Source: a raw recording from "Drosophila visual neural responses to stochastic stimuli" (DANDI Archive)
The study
The authors alter single cell types in the fly's motion-detection circuit, mainly through ion channel expression, and ask how the timing of their signals relates to the speed tuning of the direction-selective T4 (light-edge) and T5 (dark-edge) neurons. T4 receives excitation from Mi1 and Tm3 and inhibition from Mi4 and the amacrine cell CT1.

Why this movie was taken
It is one of many recordings across manipulated and control genotypes, not chosen for what it shows. This living female expresses tetanus toxin in CT1 to block its synaptic output (T4T5_GC6f_CT1_TNT). Two-photon imaging (930 nm) of the optic lobe records GCaMP6f in T4 and T5, brighter as calcium rises. Left: fluorescence, fixed contrast. Right: dF/F against each pixel's 25th percentile in this clip, -44.2% (black) to +564.1% (white), so no change is dark grey. The clip covers 0 to 59.69 s, raw frames 1-780 of 12762, four averaged per frame (about 0.31 s), assuming 13 Hz; the series header says 3 Hz, taken as an error. Smoothed by 1 px; apparently already motion-corrected, so black margins and jumps may occur. Stripes or uniform flicker are probably stray stimulus light. Stimulus content and timing, scale and orientation are not recorded.

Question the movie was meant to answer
With CT1 output blocked, does T4/T5 calcium change during this minute of a visual-stimulus session, and if so where and when?

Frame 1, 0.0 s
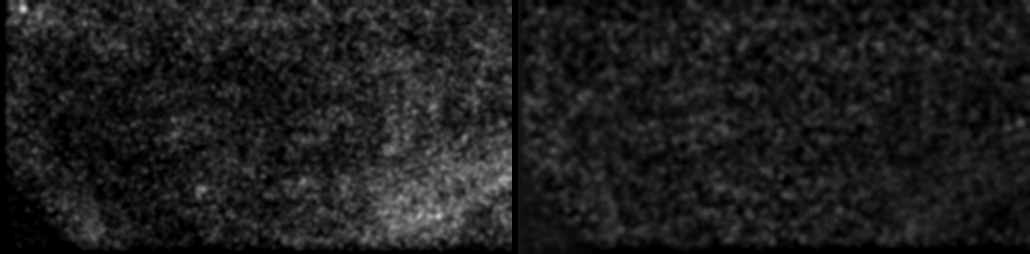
T4 and T5 are the first strongly direction-selective neurons of the fly's motion pathway. Their dendrites lie in the inner medulla (T4) and outer lobula (T5), and their axons end in four lobula plate layers, one per preferred direction. A T4 cell compares light signals from neighbouring points in space. Mi1 and Tm3 excite it centrally, while inhibition from Mi4 and CT1, offset to one side, helps cancel motion in the wrong direction. CT1, a GABA-releasing amacrine cell, also contacts T5 dendrites. Here tetanus toxin in CT1 cleaves synaptobrevin, so its vesicles should not release GABA. T4 keeps Mi4, whereas T5 probably has less inhibition left. The experiment asks how T4 and T5 calcium then responds to visual stimuli.

At the start the T4/T5 population is quiet: dF/F stays near the dark grey of no change, with only speckle from low photon counts, and the close-up shows no responding process above that noise. Resting GCaMP6f is dim over most of the neuropil and brighter in one broad band, which probably holds denser T4/T5 processes and need not be more active. Without known orientation, I cannot assign that band to medulla, lobula or lobula plate. Losing CT1 output has therefore not left these cells obviously and continuously firing, although dF/F cannot reveal a steadily raised baseline.

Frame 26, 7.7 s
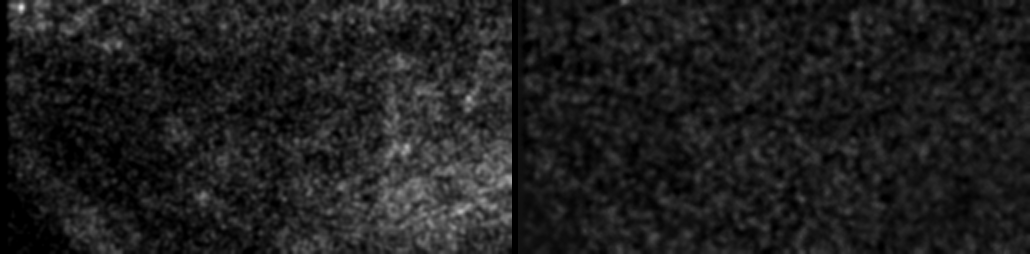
T4 and T5 stay quiet through nearly all of these first eight seconds. The one exception is at 0.3 s, when the whole labelled tissue brightens by about a sixth and settles again by about 1.5 s. The dense band, the central neuropil and the border rise in proportion, so this could be a brief population-wide calcium rise at the start of the recording or a small change in depth. Afterwards dF/F remains a fine-grained speckle near no change, with no layer or group of neighbouring processes rising together. A few small spots brighten, but none holds from one moment to the next, so I cannot separate them from photon noise or slight tissue movement.

T4 and T5 normally respond little unless an edge moves in their preferred direction. Stray stimulus light outside the tissue also stays low and steady here, so the likeliest reading is that no effective motion is reaching these cells yet. The remaining inhibition, including Mi4 onto T4, may help keep them quiet with CT1 silenced. Small depolarisations that open few calcium channels, or transients lasting under a second, could still have gone unseen.

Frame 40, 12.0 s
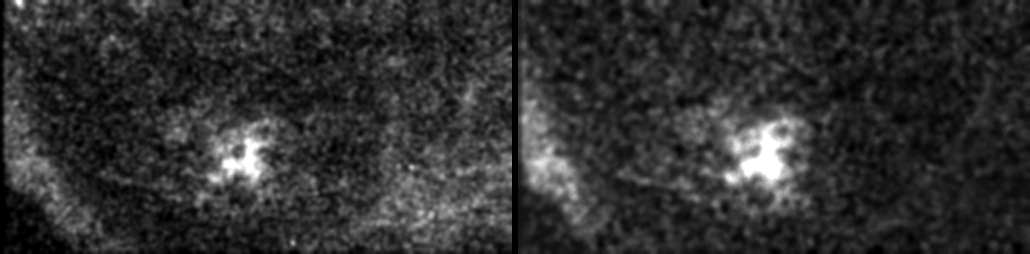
T4 and T5 leave their quiet state, and calcium begins to travel through the population. A compact patch beside the dense band rises from 8.9 s, peaks at 9.5 s and fades over the next second or so. At 11.1 s beaded processes at the far corner of the tissue light up; by 11.4 s an oblique strip leading inward is active, at 11.7 s the peak lies at its inner end, and at 12.0 s a strong cluster has formed further on in central neuropil. The corner is then nearly silent again. A second branch enters the border strip from the same corner and slides along the tissue edge. The dense band hardly changes.

Stray stimulus light outside the tissue climbs by about half over these seconds, as it does at the same time in other flies of this dataset, controls included. T4 and T5 are retinotopic, so the ordered advance is best explained by a light edge crossing neighbouring receptive fields. Light edges drive T4 rather than T5 (PMC5582866), so T4 probably carries most of this response. The two branches could be dendrites and axon terminals of related cells, but this is a guess. The rapid fading at the corner shows that excitation can still end promptly with CT1 output blocked; the size of the responses cannot be credited to CT1 loss without a matched control.

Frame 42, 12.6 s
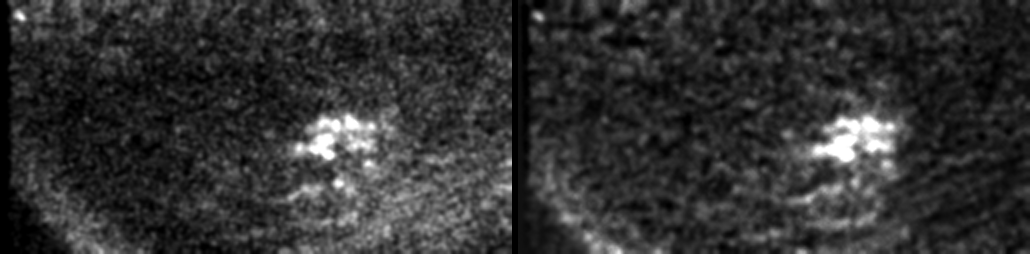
The T4/T5 wave keeps travelling toward the dense band, with neighbouring processes recruited in sequence. By 12.3 s the strongest calcium has moved from the first central cluster to formerly quiet neuropil nearer the band, while the first cluster still holds about half of its peak; by 12.6 s it has fallen to a faint residue. At 12.6 s part of this second group stays bright while beaded processes join on its far side, and thin strands light up beside it. Over the same interval the active zone of the border strip slides along the tissue edge and weakens. A slight image shift at 12.6 s is far too small to explain this.

This strengthens the idea of a moving edge crossing retinotopic receptive fields. The simultaneous advance at both sites fits two retinotopic levels, perhaps dendrites and terminals, though separate cell groups are possible. Each site probably fades as its excitation passes and calcium is cleared. With CT1 output blocked, activity therefore remains local and brief; direction selectivity cannot be judged from one direction alone.

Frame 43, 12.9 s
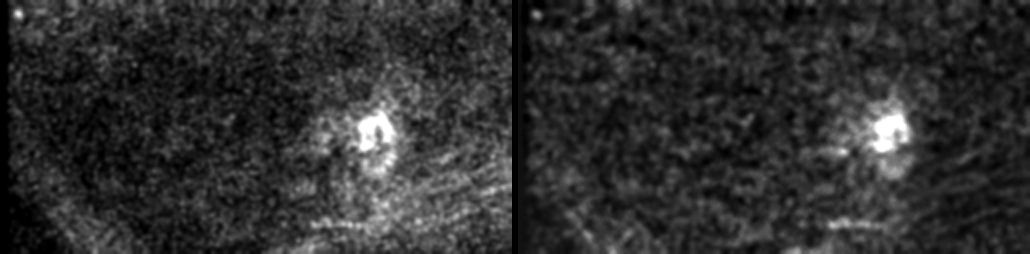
The wave of T4/T5 excitation moves on in the same direction, and the cells behind it fall quiet. The beaded processes that had just joined on the far side now form the compact peak at 12.9 s, while the cluster that was brightest at 12.6 s has dropped to a faint residue with one short streak. Such a steep fall within one 0.31 s step fits brief excitation followed by calcium clearance and GCaMP6f's fairly fast decay. It also shows that activity can still end promptly without CT1 output, perhaps helped by Mi4 in T4 or simply by loss of excitatory drive.

Continued recruitment in one direction strengthens the moving-edge reading. The dim halo around the peak may be weakly driven neighbours or out-of-focus signal. Below it, one thin strand stays active while others fade. The border strip is nearly at baseline, but its activity was sliding toward the edge of the field and may have left view, so its pairing with the main site remains unproven.

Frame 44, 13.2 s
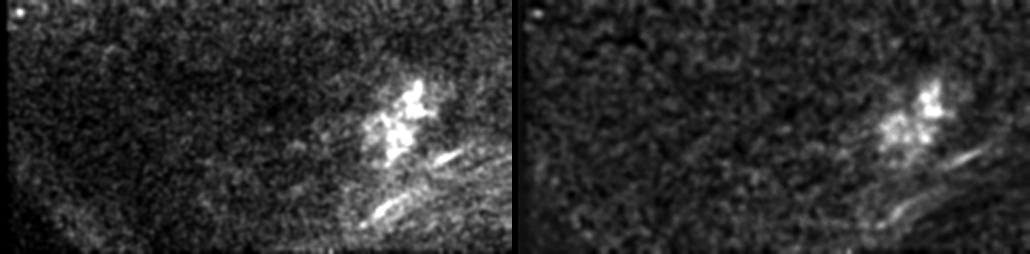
T4/T5 excitation advances again into new processes on the far side, but this time the trailing group stays partly active. The 12.9 s peak has broken into weaker beads, while a small cluster just beyond it is now strongest. Because the beads outlast the steep fall seen one step earlier, calcium is probably still clearing there, or several cells are being driven in overlap as the presumed edge passes.

Two slender strands along the dense band also light up while the earlier thin strand fades, so recruitment shifts in the same direction there. Their length and parallel course suggest neurites, perhaps axons linking dendrites to lobula plate terminals, carrying calcium in the same or neighbouring cells as the cluster. I cannot trace a connection. This refines my earlier view: the band is mostly unresponsive as a whole, but individual processes in or beside it do respond. With CT1 output blocked, activity remains confined to a few retinotopic neighbours rather than spreading through the population.

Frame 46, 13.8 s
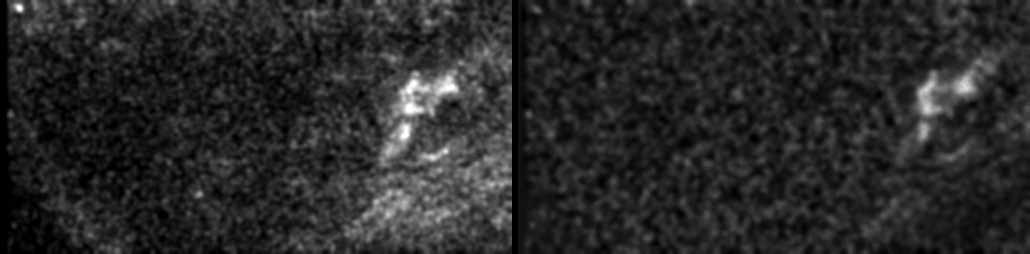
T4/T5 excitation is now fading more than it is travelling. At 13.5 s it still recruits new processes on the far side as an arm grows out from the leading cluster, while the trailing beads of 13.2 s drop away. By 13.8 s the arm reaches only slightly further, and most of the group has dimmed in place to a thin chain of beads.

The leading site has stayed active for about 0.6 s, longer than the peaks that collapsed within one step. Its excitation is probably ending while calcium clears, or overlapping cells prolong it. The presumed edge may be slowing, or leaving the receptive fields sampled here.

The strands by the dense band end on their own schedule: the lower one is almost gone by 13.8 s, while a short, curved segment remains of the upper. Faster clearance in thin neurites could explain this, though a slight focus shift could also hide a fine process. With CT1 output blocked, the response still ends locally, without lingering across the population.

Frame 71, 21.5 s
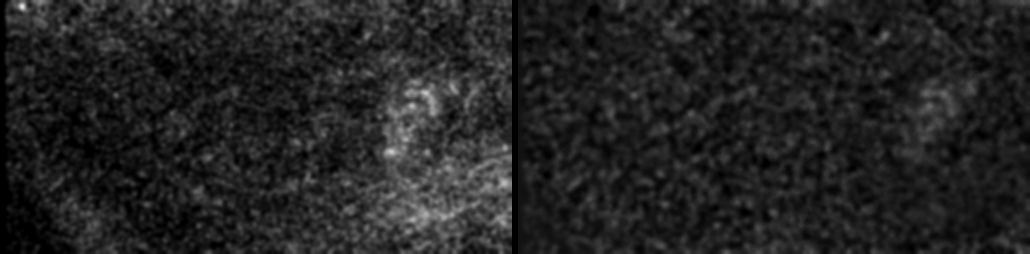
The T4/T5 group beside the dense band finishes its first response in stages, falls silent, then responds again more weakly. After 13.8 s its calcium drops to less than half by 14.2 s, but flares again at 14.8 s before sinking to a diffuse residue at 15.1 s and a faint patch at 16.3 s. A rebound in the middle of the tail cannot come from calcium clearance alone, so some of these cells are probably driven again during it, even though other sites emptied within one step at 12.9 s.

From about 17 to 19.5 s the group is at baseline while stray stimulus light stays high, so steady brightness does not hold these cells active. At 20.3 s calcium returns in much the same branched arrangement, dips, reaches a second and slightly stronger peak at 21.2 s, and is falling at 21.5 s. The repeated layout points to many of the same neurites being re-excited, probably by a stimulus that is weak or poorly matched to their preferred direction; spontaneous activity remains possible. The dense band keeps its place throughout, which argues against focus explaining the silence. With CT1 output blocked, these cells can still reset and respond again.

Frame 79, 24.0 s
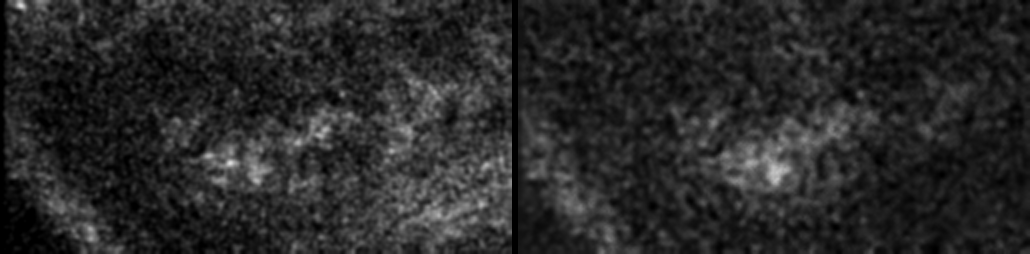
A second wave of T4/T5 excitation begins and follows the path of the one near 12 s. The group beside the dense band fades to at most a faint trace through 23.1 s. At 23.4 s the far corner of the tissue brightens weakly; by 23.7 s calcium has risen in central neuropil and in the border strip; at 24.0 s the central activity is stronger and reaches toward the dense band as an oblique arm, while the border strip's active zone has slid along the tissue edge, as before.

The same order along the same track argues for a moving stimulus over random spontaneous firing, and makes the pairing of the two sites more convincing. The contrast, however, is probably opposite: stray stimulus light is now falling, at the same time as in other flies of the dataset, so this is probably a dark edge moving in the direction of the earlier light edge. T5 responds to dark edges (PMC5582866), so T5 probably carries much of this wave and T4 the first. The border strip responds only about half as strongly as it did to the light edge, which would fit a strip rich in T4 processes. Without CT1 output, both edge polarities still give local, ordered responses.

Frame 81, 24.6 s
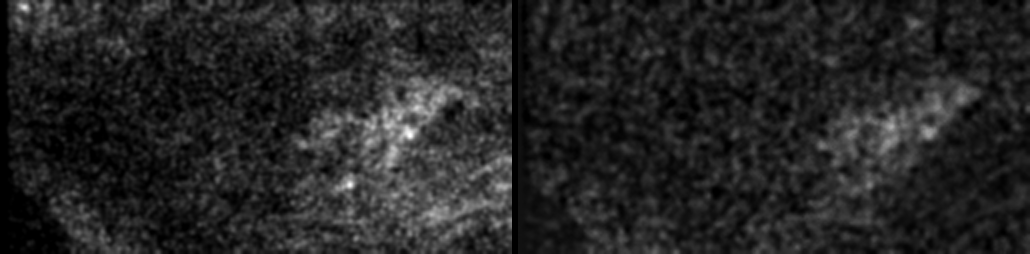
The second wave of T4/T5 excitation advances toward the dense band, concentrating briefly in a few processes before spreading more weakly. At 24.3 s the arm that was recruited last becomes a sharply bounded, hooked cluster with strong calcium, while the first cluster drops to a faint residue. By 24.6 s that peak has collapsed and a dimmer, broader oblique zone beyond it is active. This zone was already faintly raised at 24.3 s, so recruitment overlaps. The border strip again weakens toward baseline as its activity slides.

The order matches 12.0 to 12.6 s, strengthening the repeated-edge reading, but the leading group is now more diffuse. The edge may match these cells' preferred direction less well, or many neighbours may be weakly driven. The hooked cluster's fall is about as fast as GCaMP6f allows, so a slight focus change may contribute. With CT1 output blocked, strong excitation still stays local and ends quickly, although Mi4's part cannot be isolated here.

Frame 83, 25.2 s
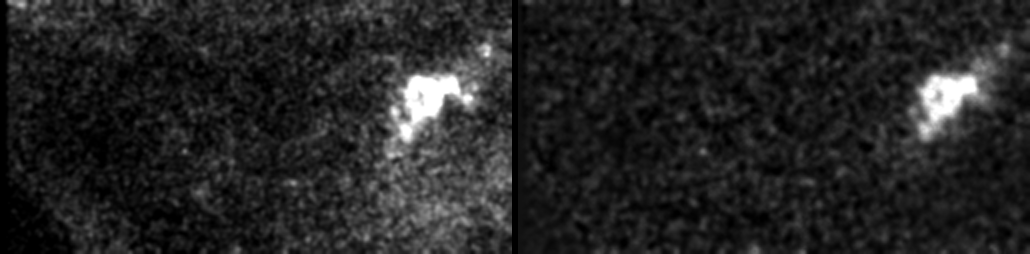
The leading T4/T5 group moves from weak, diffuse recruitment to the strongest local excitation of this second wave. At 24.9 s calcium jumps in the far part of the zone that was faintly active at 24.6 s, while the near part fades. By 25.2 s the group has brightened further, reaching the top of the dF/F scale so its true peak is unknown, and a weak streak with a small spot extends ahead in the same direction.

This corrects my suggestion that the edge suits these cells less well: the diffuse signal was probably their early, subthreshold-like drive or a scatter of weakly driven neighbours. Many neighbouring processes now probably receive strong excitation together, so their calcium builds over two steps instead of collapsing in one. The dense band stays unresponsive, and the sharp boundary facing it may mark a layer with another preferred direction. Reduced CT1 inhibition could enlarge this response, but that needs a control.

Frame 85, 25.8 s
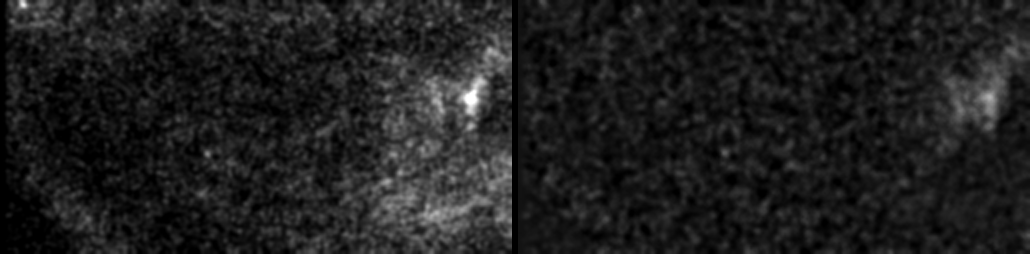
The second wave of T4/T5 excitation passes its peak and moves to the far side of the group while the strongly driven cells shut down. At 25.5 s calcium in the former peak has dropped to a moderate, patchy level, while neighbouring far-side processes, only weakly active at 25.2 s, have risen to a similar level. By 25.8 s both have faded, leaving one small far-side cluster and faint activity trailing on toward the edge of the field.

The trailing side empties first, as expected if an edge has moved on and excitation ends there before calcium and GCaMP6f recover. Stray stimulus light is reaching its low, steady level at the same moment, which fits a dark edge completing its sweep. The fading comes about 1.8 s after the central group and border strip are jointly active, as in the first wave, which favours a shared stimulus. Even this largest response ends quickly. If the toxin has silenced CT1 as intended, CT1 release is not essential for termination, and Mi4 onto T4 or simple loss of drive could suffice.

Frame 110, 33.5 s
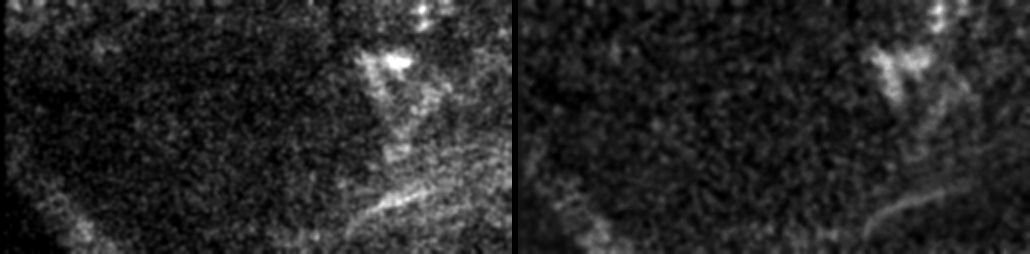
T4 and T5 fall silent for several seconds, then respond again in an ordered start. The far-side cluster rebrightens at 26.2 s and is at baseline by 26.8 s, and no group of processes rises through 32.6 s. At 32.9 s a long curved strand along the dense band lights up first. By 33.2 s the band as a whole is about a third brighter and a beaded cluster has appeared at the neuropil edge above it. At 33.5 s a branched group in the neuropil above the band and the border strip join, while the strand is fading. The strand is probably a neurite or fine bundle. The band can therefore respond, although it stayed flat during the second wave.

Stray stimulus light rises again from about 33 s, some 24 s after its first rise, so a second light edge is the likeliest drive and T4 the likeliest main carrier. The order differs from the first light wave: activity starts at the band instead of the far corner, and the branched group lies further from the band than the processes used before. A different direction of motion is likely. Without CT1 output, quiet intervals persist between responses.

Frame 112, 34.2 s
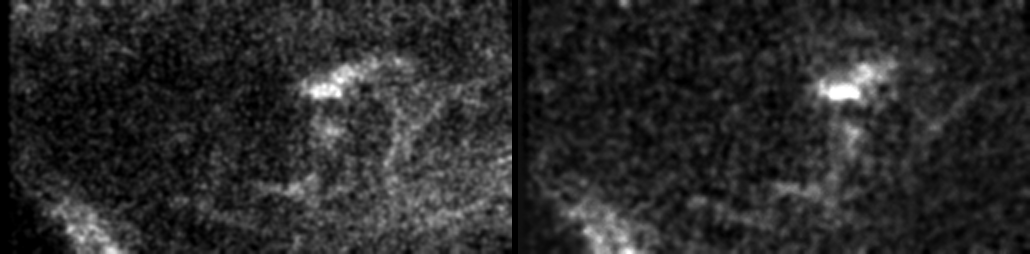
The T4/T5 response that began near the band is a travelling wave, and it now moves away from the dense band into central neuropil, opposite to the first two waves. By 33.8 s the beaded cluster has gone dark and the branched group has spread toward the centre. By 34.2 s calcium is concentrated in a compact leading cluster at the top of the dF/F scale, with a weaker trailing arm. A fainter column of processes below shifts the same way, while the curved strand has largely faded by 33.8 s. The displacement is far larger than the slight image shift.

The border strip now strengthens as activity enters the centre, whereas before it weakened as activity left. This supports the pairing of the two sites as matched retinotopic positions, crossed here in reverse order.

A light edge moving the opposite way is likely. The strongest processes form a stratum parallel to the one used by both earlier waves but further from the dense band, with little overlap, while the earlier stratum is only weakly active. T4 and T5 axons with opposite preferences end in different lobula plate layers (PMC5582866), so another subtype in a neighbouring layer probably carries this response, rather than the same cells having lost their selectivity. The layer itself cannot be named without orientation.

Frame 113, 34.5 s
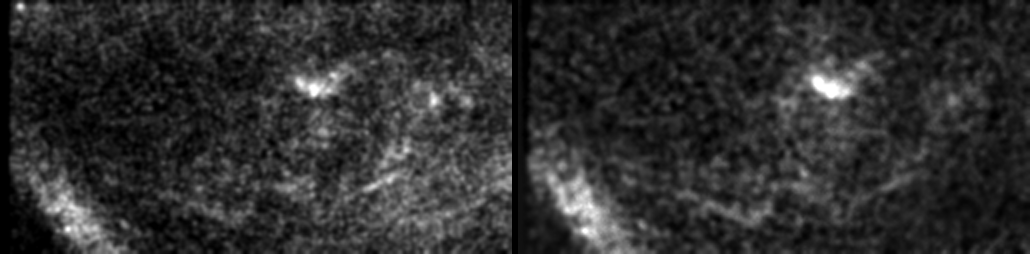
The T4/T5 wave keeps moving in its reversed direction, now mainly in the border strip. At 34.5 s calcium there is stronger and has spread along the tissue edge into processes that were near baseline at 34.2 s, while the part active earlier stays raised. The activity now extends into view instead of leaving it, which supports retinotopic cells being crossed in the opposite order.

The central group advances only slightly. Its leading cluster stays strongly active while the trailing arm and the column below fade, so cells behind are losing drive as those in front hold calcium. The unequal advance need not break the pairing: the two levels may map visual space at different scales, or calcium may outlast excitation centrally. It does leave room for two separate groups.

A thin, kinked strand in the lower neuropil and another beside the dense band also rise weakly, probably as active neurites, though a small focus change may reveal them. Without CT1 output, activity still follows a local, ordered path.

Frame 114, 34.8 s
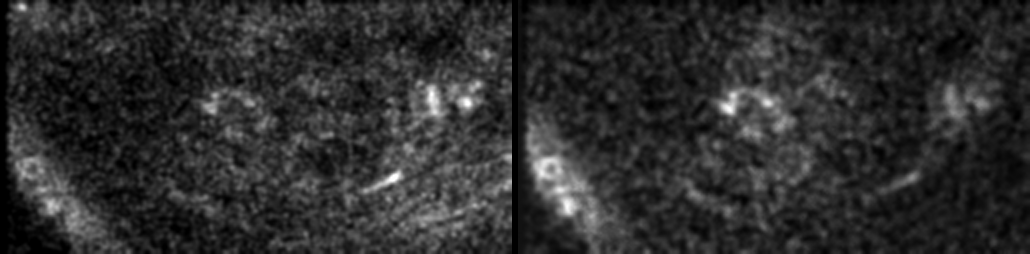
The reversed T4/T5 wave takes another large step into central neuropil. The compact cluster that dominated at 34.5 s falls to a faint arc, while beaded processes ahead of it light up in a loose ring. That collapse within one step makes slow clearance an unlikely reason for the cluster's earlier persistence; continued drive to those cells fits better. The beads are weaker than the previous peak, so excitation is probably now shared among several neighbouring neurites.

The border strip advances too: calcium concentrates further along the tissue edge while the part strong at 34.5 s dims, which again supports matched retinotopic positions. One small site there has a dark centre and bright rim, perhaps a cell body with GCaMP6f excluded from its nucleus, or processes around an unlabelled profile.

A patch and short strand beside the dense band also rise modestly, but fine texture sharpens there too, so a focus change may contribute. Without CT1 output, trailing excitation still ends promptly.

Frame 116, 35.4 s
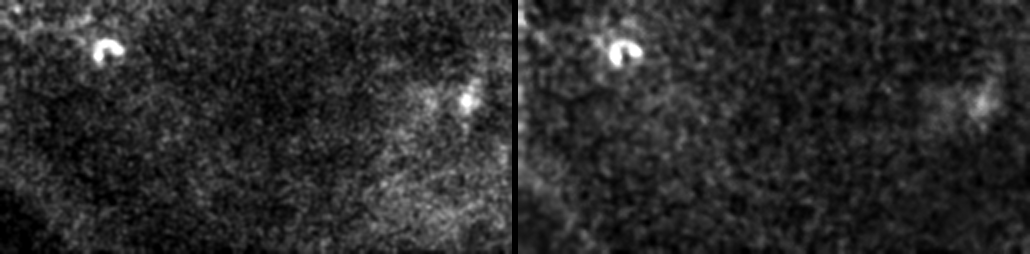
The reversed T4/T5 wave completes its crossing and arrives near the far corner of the tissue, where the first wave began. By 35.1 s the ring of beads has collapsed to a faint streak and weak, scattered activity lies between it and the corner. At 35.4 s a hooked structure close to the corner reaches the top of the dF/F scale, with fainter spots at the edge of the field. The border strip retreats toward the same corner over these frames. Successive positions are close to the mirror image of those from 11.1 to 12.6 s, and the pace is similar, about two seconds for the crossing.

The hook, a curved rim around a dark centre, could be a bent neurite or a T4/T5 cell body with GCaMP6f excluded from its nucleus. Its sudden rise is what a passing edge would give. Movement through the focal plane is a weaker explanation, because the dense band keeps its place and its brightness and the sequence runs in order at both the central and border sites. The group of processes beside the dense band also remains active, far from the wave front. Stray stimulus light is at its higher level by now, as expected once a light edge has swept most of the screen. With CT1 output blocked, activity still follows the retinotopic order in both directions.

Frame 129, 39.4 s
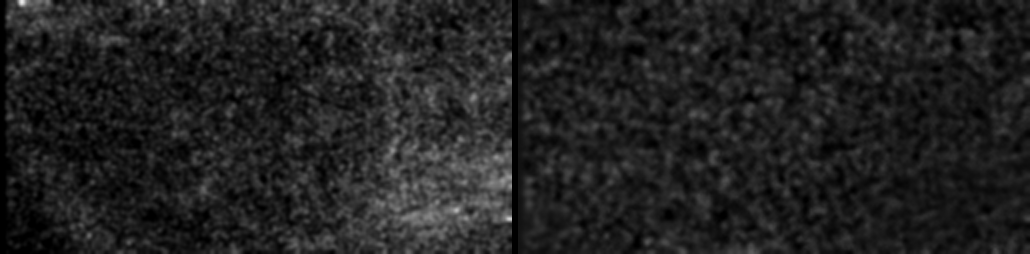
The reversed T4/T5 wave ends at the corner, and the cells beside the dense band respond last before the population falls quiet. At 35.7 s the hook persists and a row of bright spots joins it up to the edge of the field; by 36.0 s this has collapsed to a weak trace, and the border strip is back near baseline. Beside the band, activity ebbs to a faint arch at 36.0 s, builds again from 36.6 s to a clear peak at 37.2 s with a thin strand reaching along the band, narrows to one compact site at 37.5 s, turns patchy and is at baseline by 39.1 s.

Simple calcium clearance would not rebrighten, so these neurites are being driven afresh. In the first light sweep the patch beside the band came before the corner; now it comes after. That reversed order supports an edge moving the opposite way across the same retinotopic map, with the patch sampling a region crossed near one end of the sweep.

Stray stimulus light holds steady at its higher level after about 37 s, and the dense band remains in view, so the silence is probably real and fits an edge that has finished moving. With CT1 output blocked, prolonged local activity still ends.

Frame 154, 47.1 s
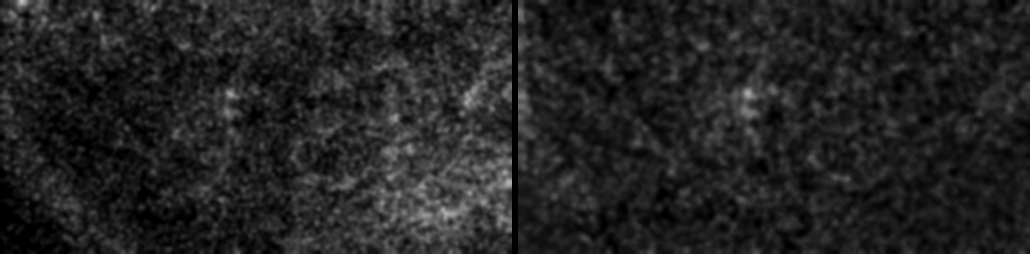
The T4/T5 population stays silent for about six more seconds, then responds weakly in sequence. Through 45.5 s no group of processes rises clearly while stray stimulus light stays high and the dense band stays in view. At 45.8 s spots in the neuropil above the dense band rise modestly and are strongest at 46.2 s. By 46.8 s faint, diffuse activity lies between them and the centre, together with a weak rise in the border strip, and at 47.1 s a small cluster with a dim halo is active in central neuropil.

The activity moves away from the band, as from 33.5 to 34.8 s, and the central cluster lies close to the ring of beads active at 34.8 s, in the stratum used by the reversed light wave. Stray stimulus light is beginning to fall, so this is probably a dark edge moving in that reversed direction and T5 the likeliest carrier. The stratum that responded strongly to the first dark edge stays near baseline, with calcium rises several times smaller. Those cells therefore still prefer one direction of dark motion with CT1 output blocked, although how strongly compared with normal flies is unknown. The weakness of the whole response suggests that few cells of the opposite preference are sampled in this plane.

